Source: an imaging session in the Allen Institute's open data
# A motor cortex neuron that was rewarded without having to fire more

For eighteen minutes, one neuron in a mouse's motor cortex controlled a water spout. The mouse won 56% of its first 55 trials and 96% of the remaining 46, which looks like a textbook case of a brain learning to drive a machine. Yet the neuron produced 18 clear bursts in the first stretch and only five in the second. Between the two, the focus of the microscope shifted. The cell became about 6% brighter at once, and 8% over the later stretch as a whole. That was enough to let measurement noise carry the spout to the mouse.

Beneath this apparent learning curve, the cortex followed a regular pattern of its own, seen in a signal shared by the cells and probably by the fibres around them. It hardly responded to the start of a trial. It rose as the mouse began to lick at the approaching spout, and it subsided within a second of her getting water, although the tongue had sped up. This patch of cortex seems more concerned with getting water than with drinking it.

## The circuit and the task

The cells lay about 125 µm deep in primary motor cortex, near the top of layer 2/3. Pyramidal neurons here combine sensory and long-range cortical input and excite the layer 5 neurons that project to the brainstem and spinal cord. Dendrites of deeper cells pass through on their way to the surface.

The mouse, a six-month-old female, made the red calcium indicator jRGECO1a under the Thy1 promoter, which labels pyramidal neurons in layers 2/3 and 5 (Dana and colleagues, 2018). Her noradrenergic axons had been targeted with a second, green indicator. I take the signals here to be the red one, although the colour was not noted. Twenty hand-picked profiles were followed at 19 frames per second. Ten were the size of cell bodies, about 8 to 10 µm across, and I take them to be pyramidal neurons. The other ten, 3 to 6 µm across, were probably dendrites or slivers of cells.

One cell body, the conditioned neuron, was coupled to the spout. I call the other nine its neighbours. After a sound cue, fluorescence above a fixed threshold moved the spout toward the mouth, with a delay of 0.1 to 0.3 s. Nine steps, about 6 mm, had to be completed within ten seconds, and a lick then released water. Other work shows that mice can learn to control optically recorded layer 2/3 neurons in tasks of this kind (Clancy and colleagues, 2014). This mouse's training history is not recorded, but she knew what the spout was for: she was already licking at it before it arrived on 73 of her 75 successful trials.

## An 8% change in brightness can account for the improvement

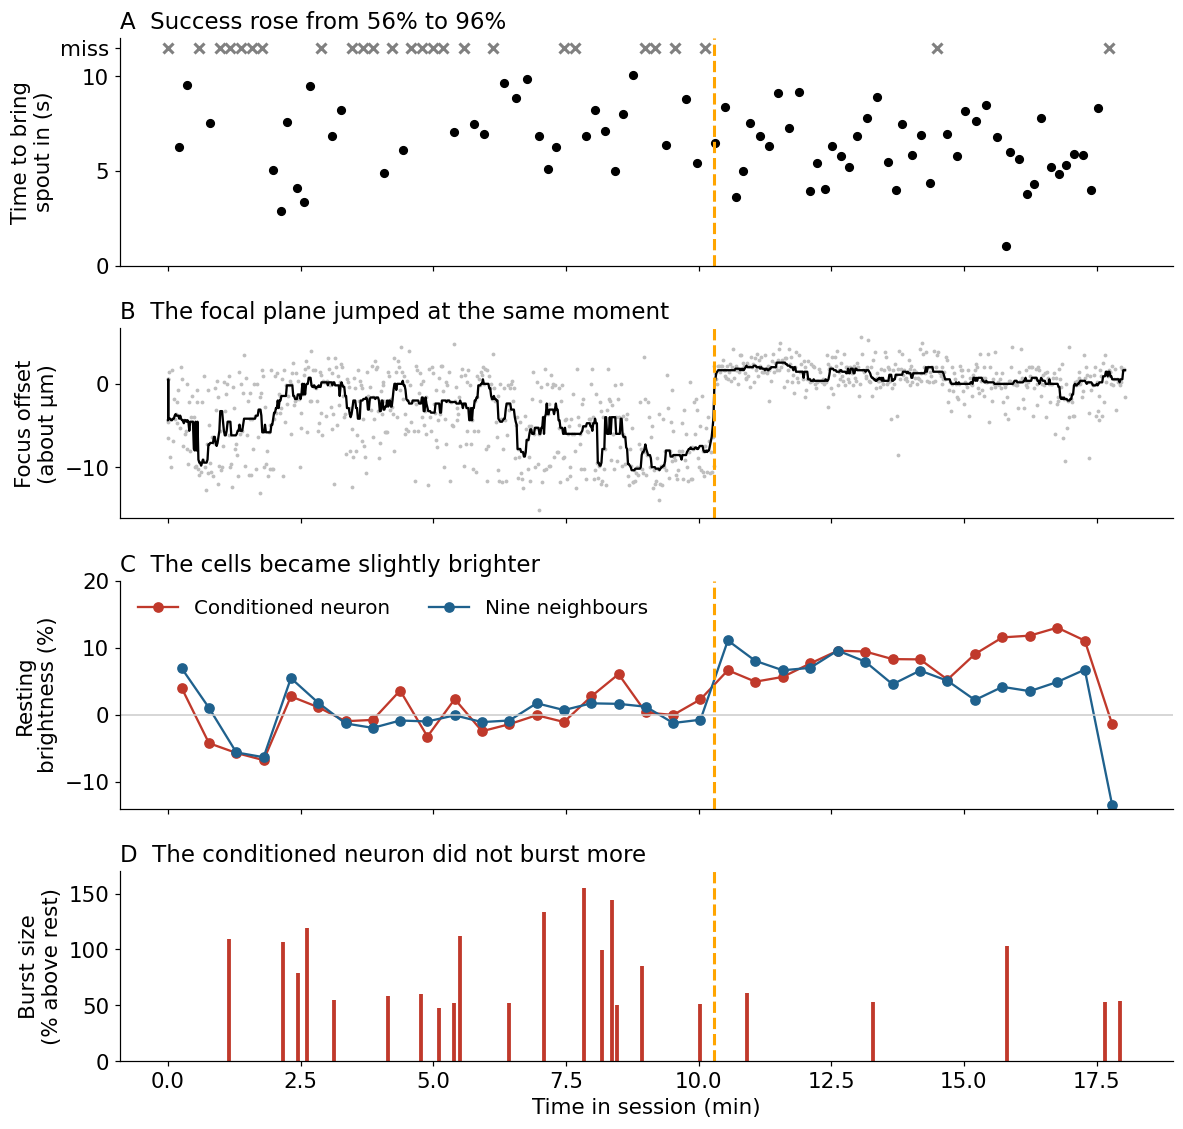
Just after ten minutes, between trials 55 and 56, the estimated focal plane moved by about 10 µm within a second and then stayed near its reference depth. Someone probably refocused the microscope, though no note says so. Eighteen of the twenty profiles were brighter in the following minute than in the preceding one. The conditioned neuron gained 6% and its typical neighbour 7%. The spout sped up at once, and the mouse won the next 25 trials in a row.

Over the whole later stretch, the conditioned neuron's resting brightness was 8% higher than before. It was higher between trials too, when brightness earned nothing. So small a change mattered because the cell was dim and the threshold was close. Its resting level rose from 19.2 to 20.7 units, the threshold stayed at 25.5, and single frames scattered by about 4.6 units. The share of frames above threshold therefore went from 12% to 18%, and the spout sped up from 0.95 to 1.42 steps per second. Winning required 0.9 steps per second. The mouse had been living on the edge of failure and was lifted clear of it.

The cell's bursts went the other way. A burst here is a calcium transient that stands well clear of the noise, probably reflecting several spikes. Their rate fell from 1.7 to 0.6 per minute (p = 0.06), and ten of the eleven largest came before the jump. The new focal plane may have shown bursts less well, and counting smaller events narrowed the gap. Neither count suggests a neuron that had learned to fire much harder.

Two observations leave room for some real change. Success crept up before the jump, from 13 of 27 trials to 18 of 28, though this is within chance and the spout's speed barely changed. And after the jump the conditioned neuron kept brightening, to about 10% above its early level, while its neighbours' gain faded from 8% to 3%. That could be a rise in steady firing too weak to resolve into events, or it could be further drift, since two of the neighbours brightened about as much. In the last half minute both the neuron and its neighbours dimmed sharply, for unknown reasons.

## The spout barely needed the neuron's bursts

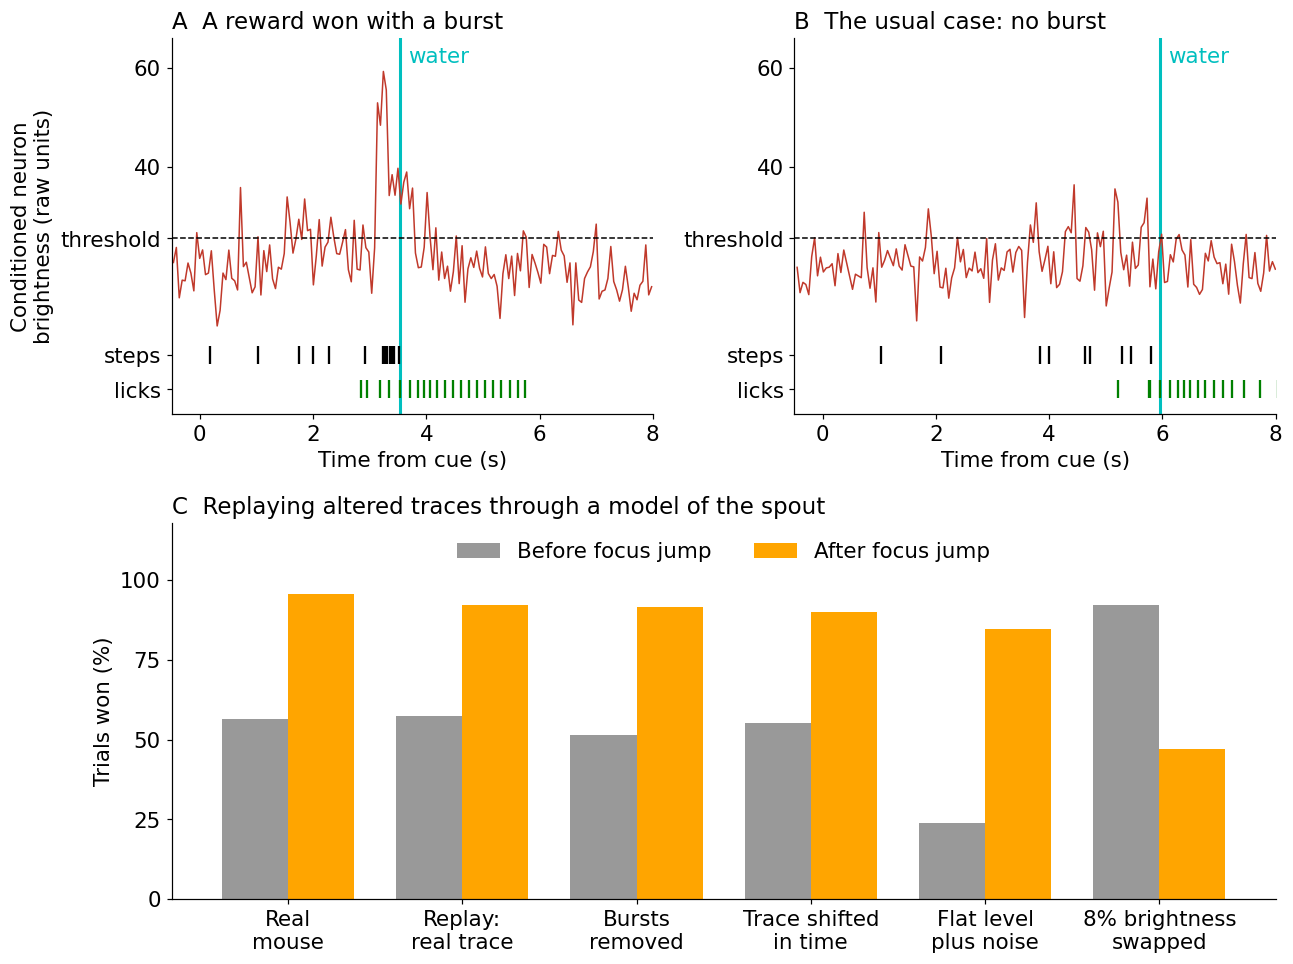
When the conditioned neuron did burst, it was effective: 17 of the 18 trials with a burst before the deadline were won. But 58 of the 75 rewards came with no detectable burst, including 40 of the 44 after the jump. Only 8% of all spout steps occurred during bursts. About three quarters of the variance in the cell's signal was frame-to-frame flicker, as expected when few photons are collected.

A model of how fluorescence moved the spout, fitted to the early trials only, shows what each part of the signal was worth. Given the real trace, it won about 58% of early trials and 92% of late ones, close to the mouse. With every burst removed it won about 52% and 92%. With the trace slid in time, so that nothing the cell did could be a response to the current trial, it won 55% and 90%. Brightening the early trace by 8% and dimming the late one by the same factor reversed the learning curve, to 92% and 47%. Even the 6% gained at the jump itself would have lifted early success to about 90%.

A perfectly steady signal with the same resting brightness and noise would have won roughly a quarter of early trials and 85% of late ones. Real fluctuations thus mattered at first and became nearly dispensable later. Reinforcement can only favour a pattern of activity if that pattern changes the outcome. After the jump a burst could still bring water sooner, but it hardly altered whether water came. My guess is that the circuit then had little reason to change.

## Between bursts, the neuron moved with its neighbours

Much of the conditioned neuron's slow fluctuation was shared with the surrounding tissue. Taken second by second, with its bursts left out, it correlated at 0.51 with the average of its nine neighbours. Chance alignments stayed below 0.09. Every pair of cell bodies was positively correlated, with a median of 0.29, and one common pattern accounted for 36% of their variance.

The neighbours therefore predicted the movement of a spout to which they were not connected. In the fifth of trial time when they were dimmest, it advanced 0.63 steps per second. In the fifth when they were brightest, it advanced 1.41.

Neither licking nor sideways movement of the brain explains this coupling. The correlation was 0.49 when the tongue was not touching the spout, and 0.48 when the tissue was nearly still. Its source is less certain. Each cell body's signal includes light from the neuropil, the mesh of axons and dendrites around it, so the shared signal may reflect local input and dendritic activity as much as the spiking of these ten cells. Either way, the interface was listening partly to the neighbourhood. Anything the mouse did to rouse this part of cortex would help to move the spout.

## The shared signal rose with the first lick, and hardly at all with the cue

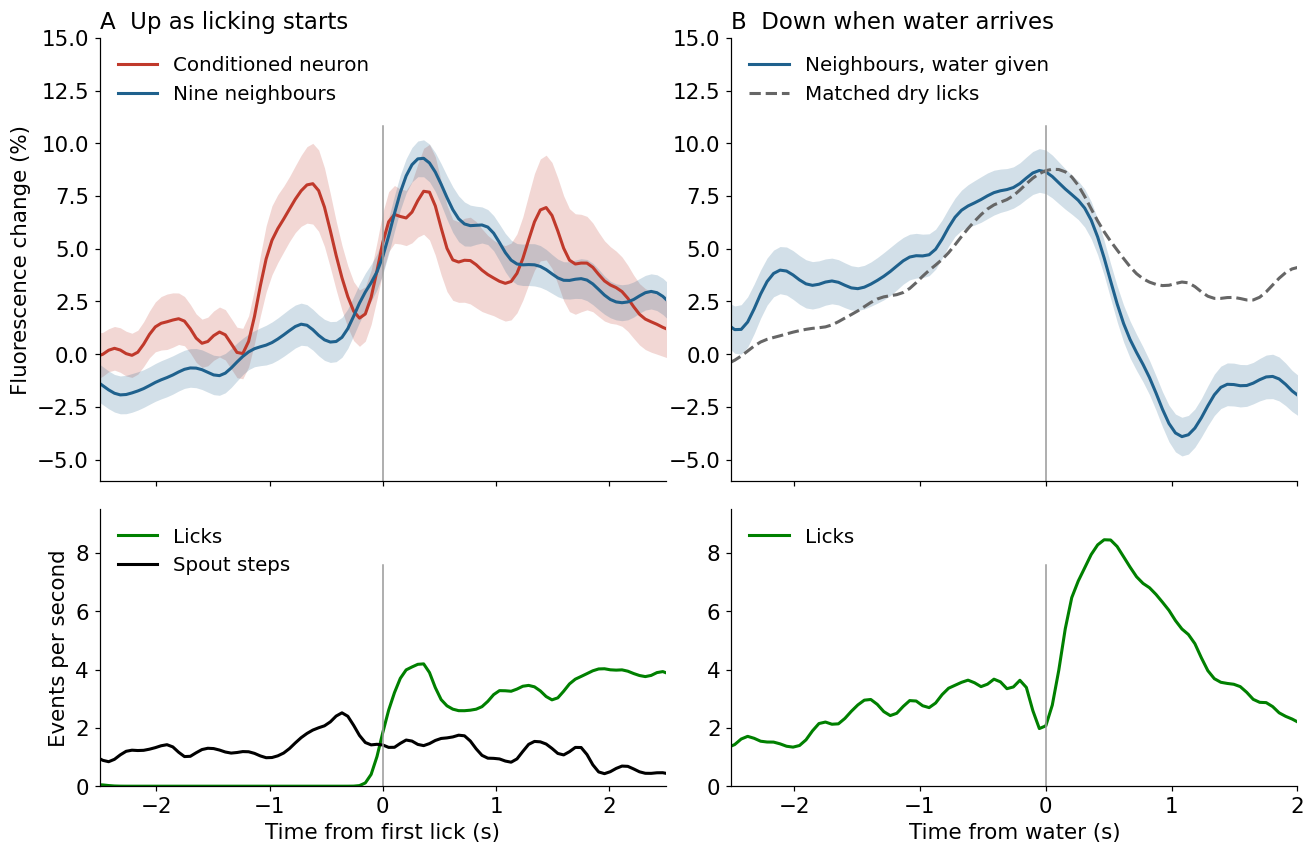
The cue had little effect. The neighbours rose by 1.4 ± 1.0% in the 0.8 s after it (mean and standard error), which is within chance, and only one of the nine responded clearly. A brief blip of about 3% may be real, but the spout was pulled back at almost the same moment. The conditioned neuron showed no reliable cue response either.

The mouse's tongue typically first touched the spout 4.6 s after the cue, and on 80 of 95 trials it did so when the spout had made four to six of its nine steps. Any earlier licks at the air went unrecorded. At first contact the neighbours rose by 8.3 ± 1.1%. All nine took part, by 4 to 13% each, and the small profiles rose as much on average, as a signal spread through the neuropil would predict.

The rise was under way in the last third of a second before contact, when the tongue and jaw were presumably already moving, and it peaked about 0.35 s afterwards. It was just as large when water was still more than a second away, so it was no response to reward. Spout steps that drew no lick were followed by no rise. Allowing for measured brain movement reduced it only to 7.0%.

This timing suits activity that accompanies an action, such as a copy of the motor command, feedback from the face, or a change of posture. Arousal could contribute, since noradrenergic and cholinergic axons across the cortex become active with movement (Collins and colleagues, 2023). Pupil size and limb movements were not available to separate these possibilities.

The conditioned neuron appears to do something more interesting. It has an extra peak about 0.7 s before the first lick, a rise of 7% when its neighbours rose only 2.5%. In an ordinary experiment this would pass for movement preparation. Here the apparatus offers a simpler account. An upward fluctuation in this one cell moves the spout, and a step either prompts a lick or brings the spout within reach of one. The step rate did nearly double 0.2 to 0.6 s before the first lick, between the cell's peak and the tongue's contact, and those steps alone predict about two thirds of the peak. The neuron probably brought on the lick by way of the spout's motor, so its lead is no evidence of planning.

## Water ended the rise while the tongue sped up

The shared signal was high during the last steps of the approach and collapsed when water arrived. The neighbours fell by 10.1 ± 0.9%, from about 8% above their average level to 2% below it, which is where they had sat early in the trial. The fall was half complete in 0.6 s and deepest at about one second. It appeared on about nine rewarded trials in ten, and clearly in eight of the nine cells. In the first half second after water, as the fall began, licking accelerated to its peak of about eight licks per second.

The cells were not simply tracking the end of licking. On the 30 trials in which the mouse was still licking hard one to two seconds after water, they fell by 9%.

Some fall is inevitable, because rewards tend to arrive when the shared signal is high, and high signals subside. After unrewarded licks that began from the same level, the signal did decline, but only about half as far. Water added a further drop of 5.5 percentage points (95% interval, 3.7 to 7.3).

The drop persisted as the mouse's licking waned. Her licks in the two seconds after water declined from 13.4 over the first fifteen rewards to 7.1 over the last fifteen, presumably as thirst eased. The cortical drop was 11% and 9% in those two sets of trials, each uncertain by about two points.

Rhythmic licking is known to be generated in the brainstem. A plausible reading is that this part of cortex is engaged while the mouse strains toward an uncertain target, and is released once drinking can run by itself. The recording cannot tell whether excitation is withdrawn or local inhibition is recruited.

The brain's own movement fits the idea of straining, and also complicates the measurement. The tissue shifted about 2 µm sideways as the mouse licked at the approaching spout and slid back one to two seconds after water. The small profiles dimmed dramatically at that time, to 13% below average and in one case 29%, which could be mistaken for powerful inhibition of dendrites. But their sensitivity to movement at other times predicted which profiles would dim most (correlation 0.81 across all twenty), although it predicted only part of the depth. I would not count that dimming as dendritic physiology.

Cell bodies were far less affected. About 8.5 points of their 10-point fall remained after allowing for movement, which was measured only once a second, and 5 points if everything that accompanied movement is blamed on it. Their fall was just as large on the third of trials in which the tissue slid least.

## Bursts were rare, brief and tied to the phase of the trial

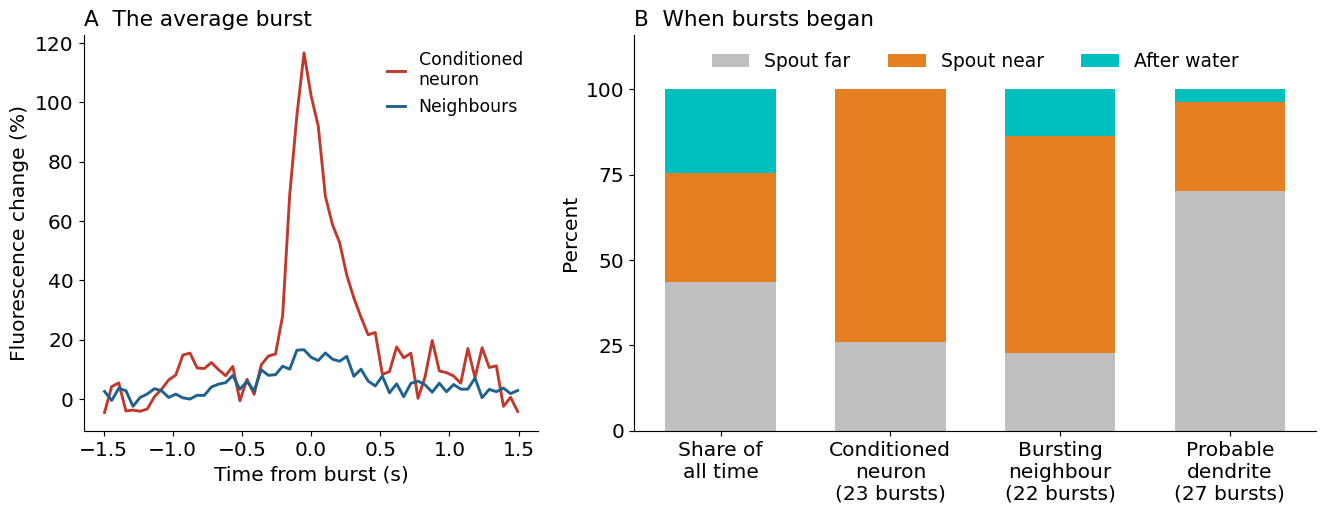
Large events were concentrated in a few cells. The twenty profiles produced 133 bursts, and no downward deflection met the same criterion. Three profiles supplied 72 of them: the conditioned neuron, one neighbour and one probable dendrite. The median profile burst about once every four minutes. Single spikes were almost certainly invisible, so these numbers describe strong events only.

The conditioned neuron's average burst roughly doubled its fluorescence and lasted 0.36 s at half height. Its neighbours rose by about 14% at the same time, so bursts rode on moments of raised local activity. Four of its 23 bursts fell within a quarter of a second of one in the bursting neighbour, where fewer than 0.5 would be expected from their shared timing within the trial. The two may receive common input, though light from a shared process cannot be excluded.

The bursts came late in the approach. The spout was near, meaning at least five steps in with no water yet, for 32% of the session. Seventeen of the conditioned neuron's 23 bursts began from that state (p < 0.001), as did 14 of the neighbour's 22. The neighbour had no control over the spout, so the preference is not peculiar to the conditioned cell. None of the conditioned neuron's bursts began between water and the next trial, a period that filled a quarter of the session. Subtracting the shared signal left much the same pattern.

The probable dendrite behaved differently. Nineteen of its 27 bursts came while the spout was still far away, a state that filled 44% of the time (p = 0.02). What mattered seems to have been the tongue. While it was idle, this profile burst about twice a minute whether the spout was far or near, and it almost stopped while the mouse licked at the near spout or drank. It may belong to a cell that falls quiet during licking. But licking also displaced the tissue and dimmed this small profile by 6%, so its bursts may simply have slipped out of view.

## What this session suggests

In this one mouse, the upper layers of motor cortex were most active while she licked at a spout that had not yet paid out, and were about equally quiet before she began and once she was drinking. The conditioned neuron belonged to that pattern. Its bursts tended to come when the spout was already close and the mouse was already trying for it, so they finished trials more often than they started them.

That suggests a loop, which remains a guess: chance fluctuations bring the spout near, the mouse reaches, reaching excites the local circuit, and the circuit pulls the spout the rest of the way. An animal could exploit such a loop without ever singling out the chosen cell. In this session even that was hardly required, because a slightly brighter image delivered the water almost regardless of what the neuron did.

